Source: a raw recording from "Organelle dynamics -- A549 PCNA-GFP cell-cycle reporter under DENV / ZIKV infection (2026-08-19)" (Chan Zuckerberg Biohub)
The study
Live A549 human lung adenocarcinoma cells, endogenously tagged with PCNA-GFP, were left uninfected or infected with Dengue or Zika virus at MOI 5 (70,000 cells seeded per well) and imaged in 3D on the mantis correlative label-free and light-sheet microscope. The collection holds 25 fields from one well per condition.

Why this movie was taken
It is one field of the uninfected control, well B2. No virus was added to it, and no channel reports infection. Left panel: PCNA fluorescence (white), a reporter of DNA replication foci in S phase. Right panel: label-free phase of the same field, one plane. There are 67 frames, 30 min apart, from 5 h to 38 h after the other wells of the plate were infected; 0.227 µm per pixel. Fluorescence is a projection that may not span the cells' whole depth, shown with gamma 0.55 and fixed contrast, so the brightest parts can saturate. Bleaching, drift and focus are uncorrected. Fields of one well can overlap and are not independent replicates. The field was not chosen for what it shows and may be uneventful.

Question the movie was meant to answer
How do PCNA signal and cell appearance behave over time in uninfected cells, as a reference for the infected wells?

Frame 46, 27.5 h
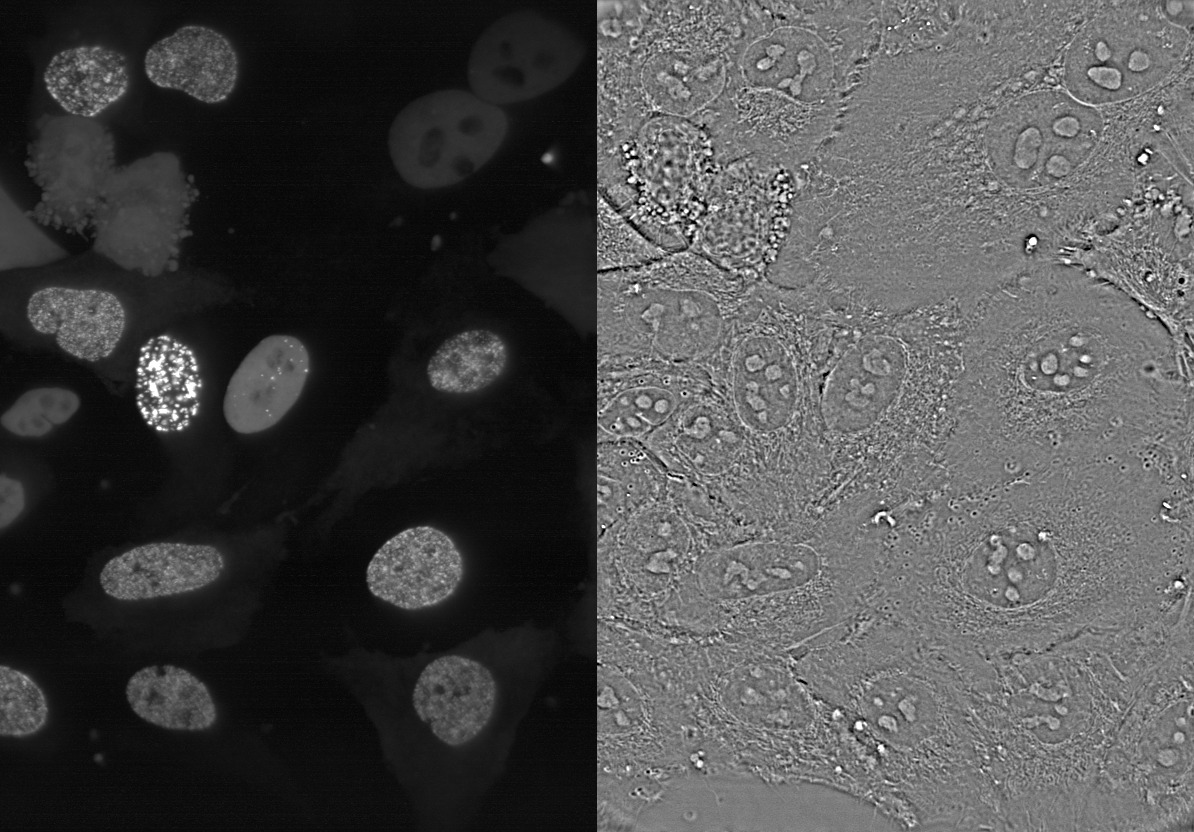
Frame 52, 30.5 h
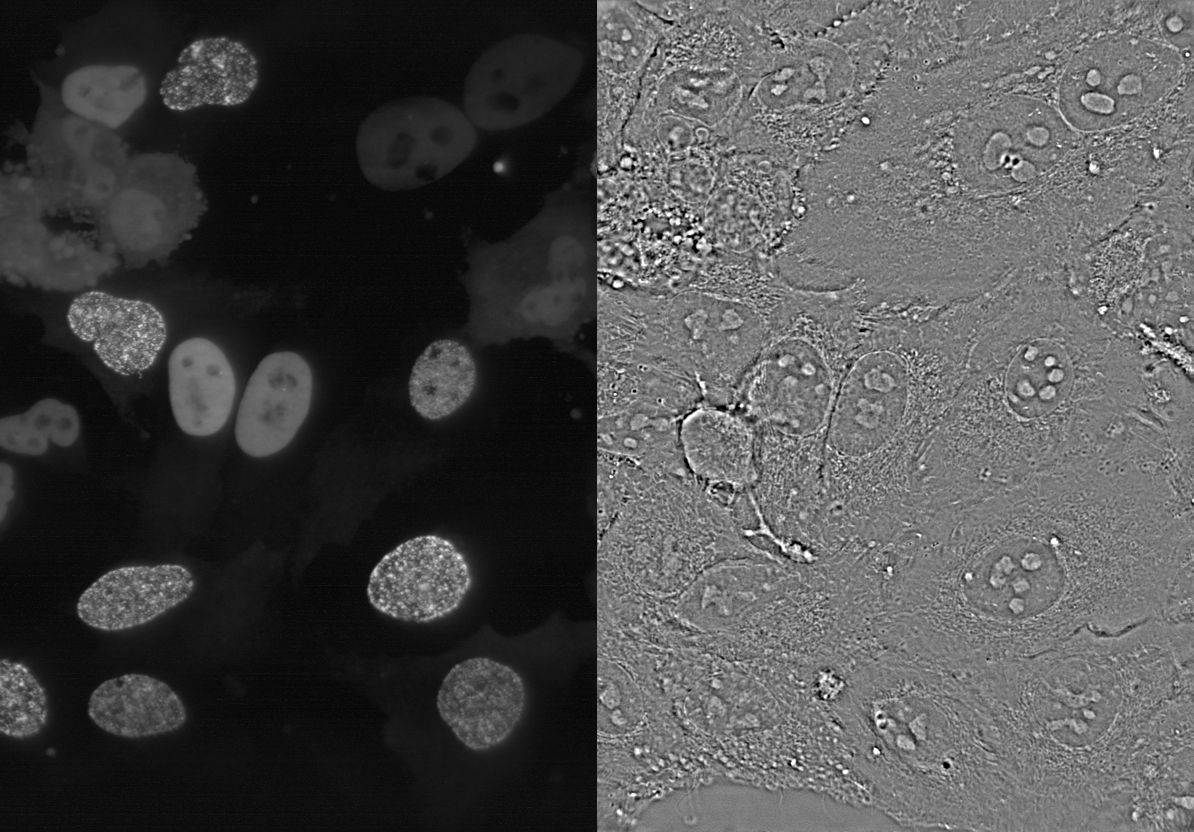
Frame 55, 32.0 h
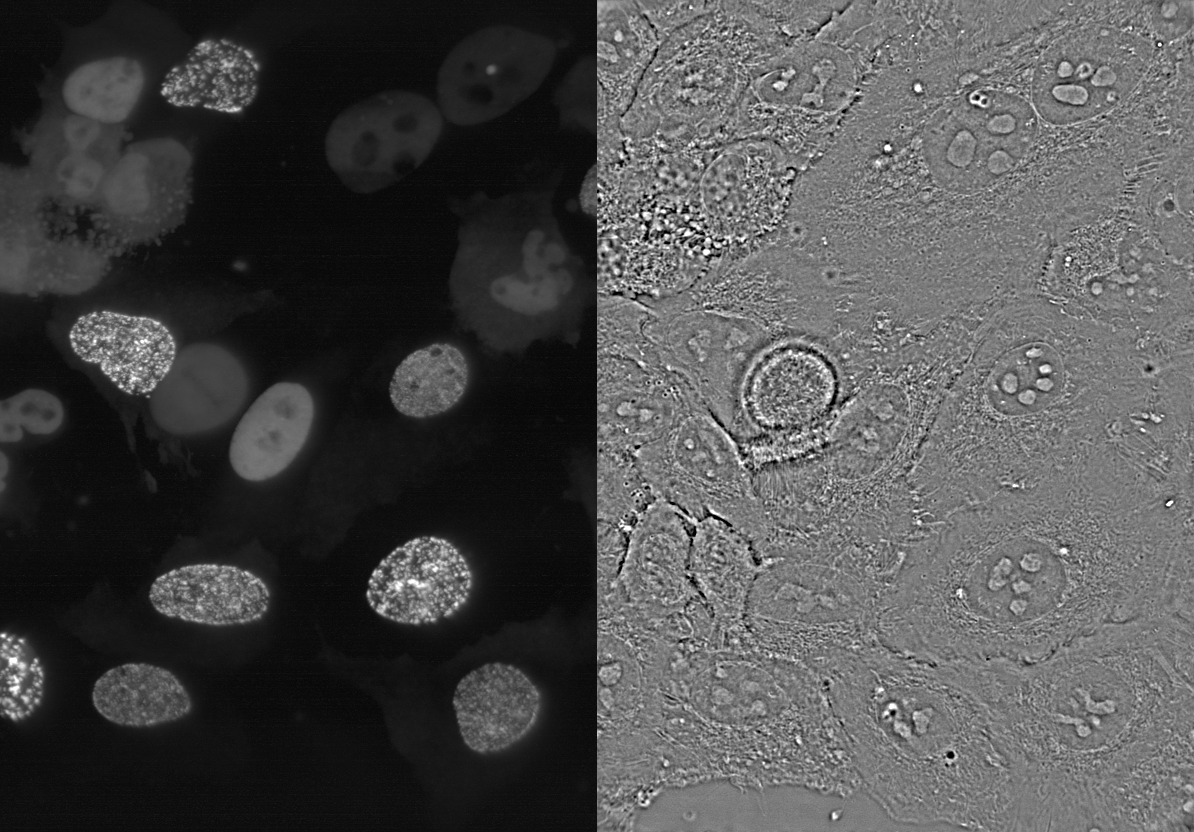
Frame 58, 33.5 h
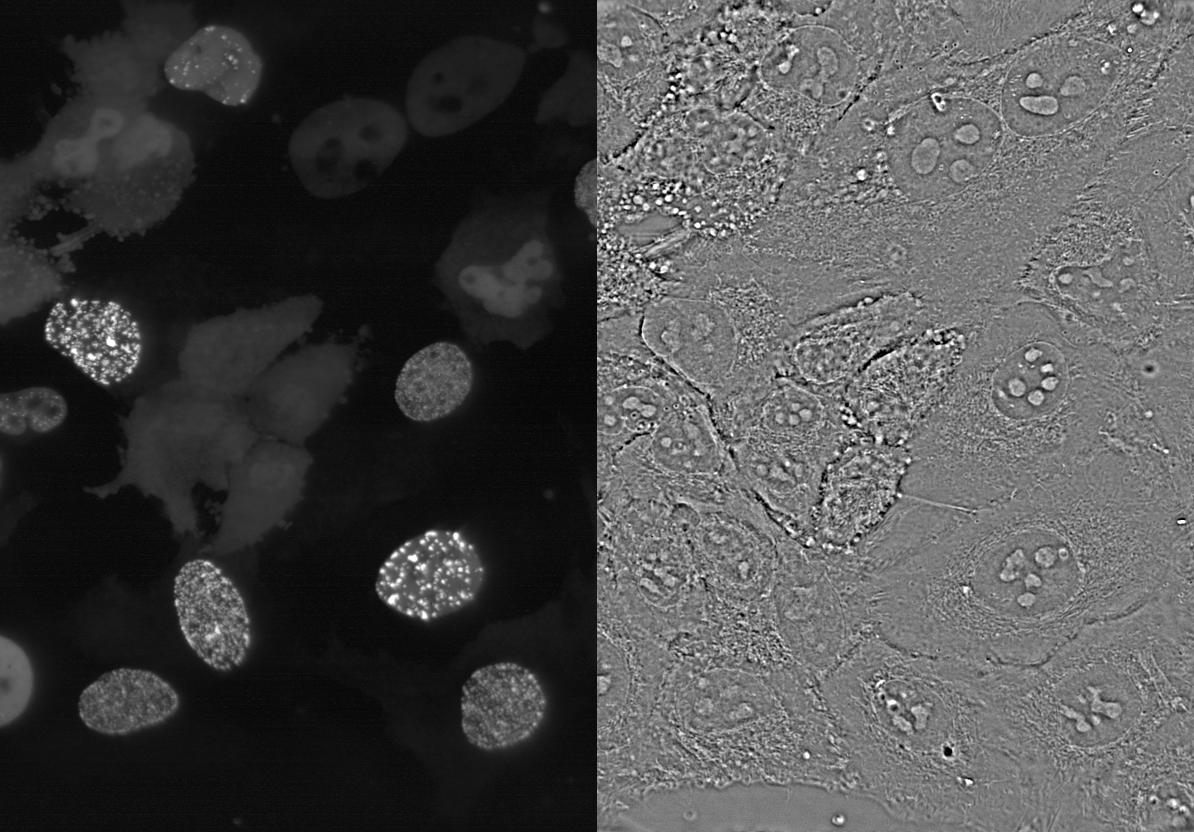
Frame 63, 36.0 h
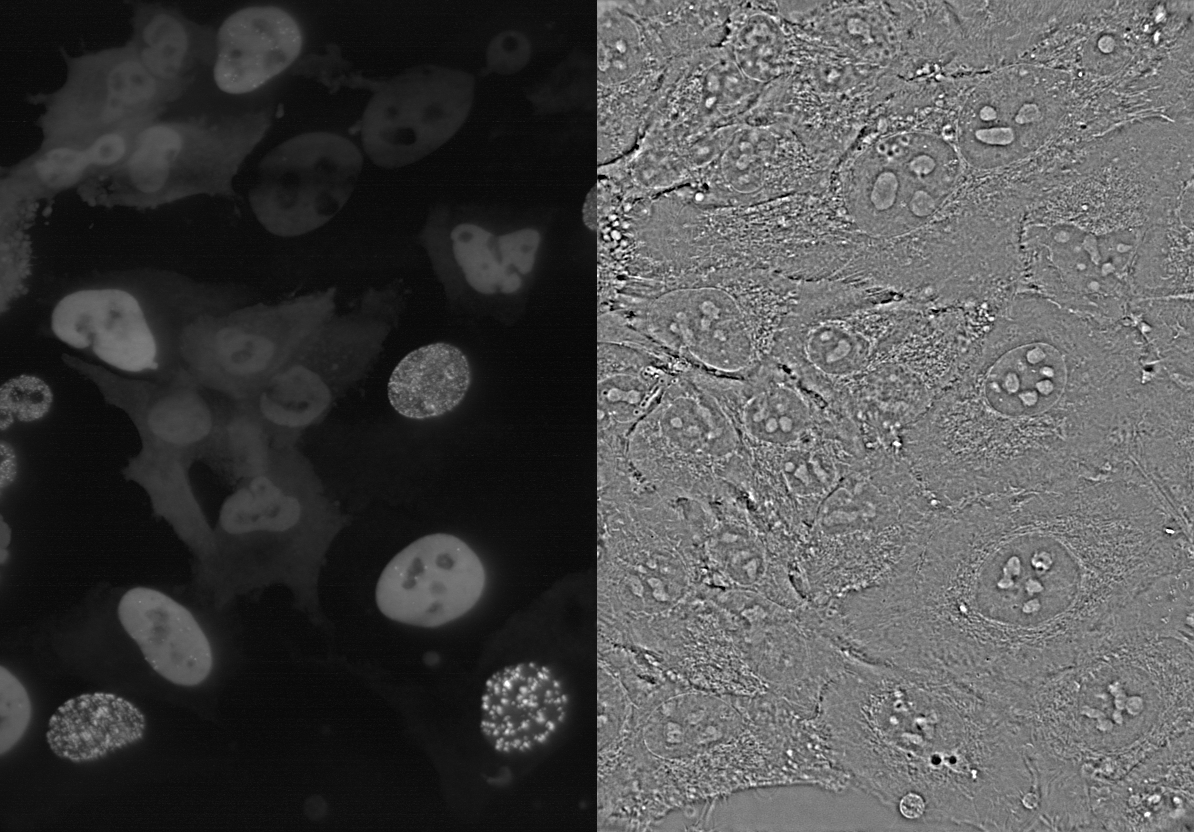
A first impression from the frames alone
Mitotic exit and nuclear rebuilding appear slower and less regular in late divisions than in early ones. Seen: daughters born at 11.5, 14.0, 15.0 and 21.0 h show re-forming nuclei within roughly 0-1 h, and most become smooth ovals. Daughters born at 26.5 h show nuclei only near 28.0 h. Those born at 32.5-33.5 h have distinct nuclei only by about 35.0 h, several of them ring-like, C-shaped or lobed at 36-38 h, with PCNA lingering in the cytoplasm. Known: fluorescence imaging can cause cumulative photodamage, and crowding or incomplete chromosome compaction can alter nuclear shape. Inference: a time-dependent stress in the control well could imitate a late infection effect. Few divisions are available, and one early daughter (14.0 h) is also lobed.

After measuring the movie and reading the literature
Late daughter nuclei look dimmer, not reliably slower
In uninfected cells, nuclei of daughters born late in filming stood out less from the cytoplasm two hours after division (9 of 12 late divisions against 2 of 16 early ones), but they did not reliably take longer to appear, and the cause is untested.

The tests that would settle the cause could not be run: there are no z-stacks, no envelope or chromatin marker, no light dose and no dark well. The test that could be run, delay against clock time in other control fields, came out against the claim of slower rebuilding.

When a cell divides, PCNA spreads through the cell and must be gathered into two new nuclei. In the main movie a nucleus took 1 h or more to become visible in 3 of 5 late divisions and 1 of 5 early ones; mean 1.10 against 0.60 h, p=0.19. Two late divisions, at 29.5 and 33 h, were as fast as early ones. In four other control fields the counts are 1 of 7 late and 1 of 11 early, rho 0.03. Dumbbell, ring and lobed nuclei are real in late daughters, but irregular shapes appear in 4 of 8 early daughters too, against 7 of 9 late (p=0.33), and in other fields from the start.

One element recurs. Two hours after anaphase the nucleus/cytoplasm ratio is below 2.5 in 9 of 12 late divisions and 2 of 16 early ones across five fields of one well; outside the main movie, 4 of 7 against 0 of 11, p=0.011, weakening to 0.083 when doubtful cases and a sparse field are left out. By five hours the main ranges overlap.

The projection could have produced this. Thick or overlapping cells put cytoplasmic PCNA over the nucleus, so 'not visible' need not mean 'not rebuilt'. The 26 h pair fits: it stays thick in phase and its cytoplasm is over twice as bright as an 11 h daughter's. The other late daughters fit less well: their cytoplasm is about as bright as in early cells and their nuclei are dimmer. Equally crowded other3 shows no long late delay, and a slow division occurs in sparser other4. I therefore put overlap and slow spreading at only about 35%, light or culture stress at 25%, and fading or less PCNA at 20%: long-lived nuclei dimmed in two fields, though bleaching alone should not alter the ratio.

The nearest paper opened, PMC10620154, found later mitoses longer under strong light; it measured mitotic duration. PhotoFiTT (PMC12738901) warns that other cumulative factors look alike. Ring-shaped nuclei are a known instability marker (PMC10822581). The record reports none of this. What is shown is narrow: in these uninfected fields, pale or misshapen newborn nuclei occur without any virus.

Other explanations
1. Cumulative light or culture stress, truly slower PCNA re-import or less PCNA (about 25%). For: ratio falls with clock time in pooled fields (rho -0.52, p=0.005); nuclei rather than cytoplasm differ in most late main daughters; published light effects worsen with later mitotic entry. Against: no delay trend in 18 other divisions; dose unknown, no dark well.
2. Bleaching or falling PCNA level plus residual haze (about 20%). For: long-lived nuclei fell 121 to 83 (other5) and 96 to 31 (other4), and late newborn nuclei are dimmer. Against: bleaching alone should not change a background-subtracted ratio; main's dim nucleus shows no steady fall until the end (28.5, 41.2, 21.4; the readings include tracking error).
3. Segregation errors in an aneuploid line (about 10% for low contrast; about 60% for odd shapes). For: lobed nuclei from early frames here and in other3 and other5, a micronucleus at 18 h; the 29.5 h daughter was lobed after about 2 h in mitosis. Against: no chromatin marker; cause not tested.
4. Chance or measurement bias (about 10%): few divisions, one well, unblinded scoring, mixed outlines.

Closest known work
Nearest: PMC10620154 (opened in passages). In human-cell fluorescence imaging under high light, cells entering mitosis later had longer mitoses. Same: a clock-time effect in illuminated, otherwise untreated cells. Differs: mitotic duration at minute sampling with dose varied; the opened passages do not treat PCNA re-import or nuclear shape. What is left as new: only a small, unexplained fall in newborn nuclear PCNA contrast in one A549 well.
PMC12738901, PhotoFiTT (opened in passages): light delays rounding and daughter appearance; warns that temperature, media or cumulative damage look similar. Differs: CHO and HeLa, no nuclear rebuilding readout in the passages read.
PMC10822581, QATS (opened in passages): toroidal nuclei as a chromosomal-instability marker, found in 80% of screened lines. Same: ring-like nuclei. Differs: DAPI images, no timing.
PMC7072206 (abstract only): excess TPX2 disturbs nuclear reformation. PMC13672370 (abstract only): mitotic slippage yields deformed nuclei.

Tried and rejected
Automatic outlines and solidity were rejected for low-contrast late daughters because they leaked into cytoplasm or neighbours; hand ellipses replaced them, so late and early values mix methods. The first statistics script crashed and was rerun with values typed in. Field-overlap correlation was inconclusive. The 32.5 h lower-left daughter may overlap a resident dim nucleus: phase shows nucleoli there but its PCNA oval lacks nucleolar holes; without that division p=0.38 for delay and 0.19 for ratio. Not tested: local density per division, G1 length by clock time (late births are censored), light dose, virus wells.

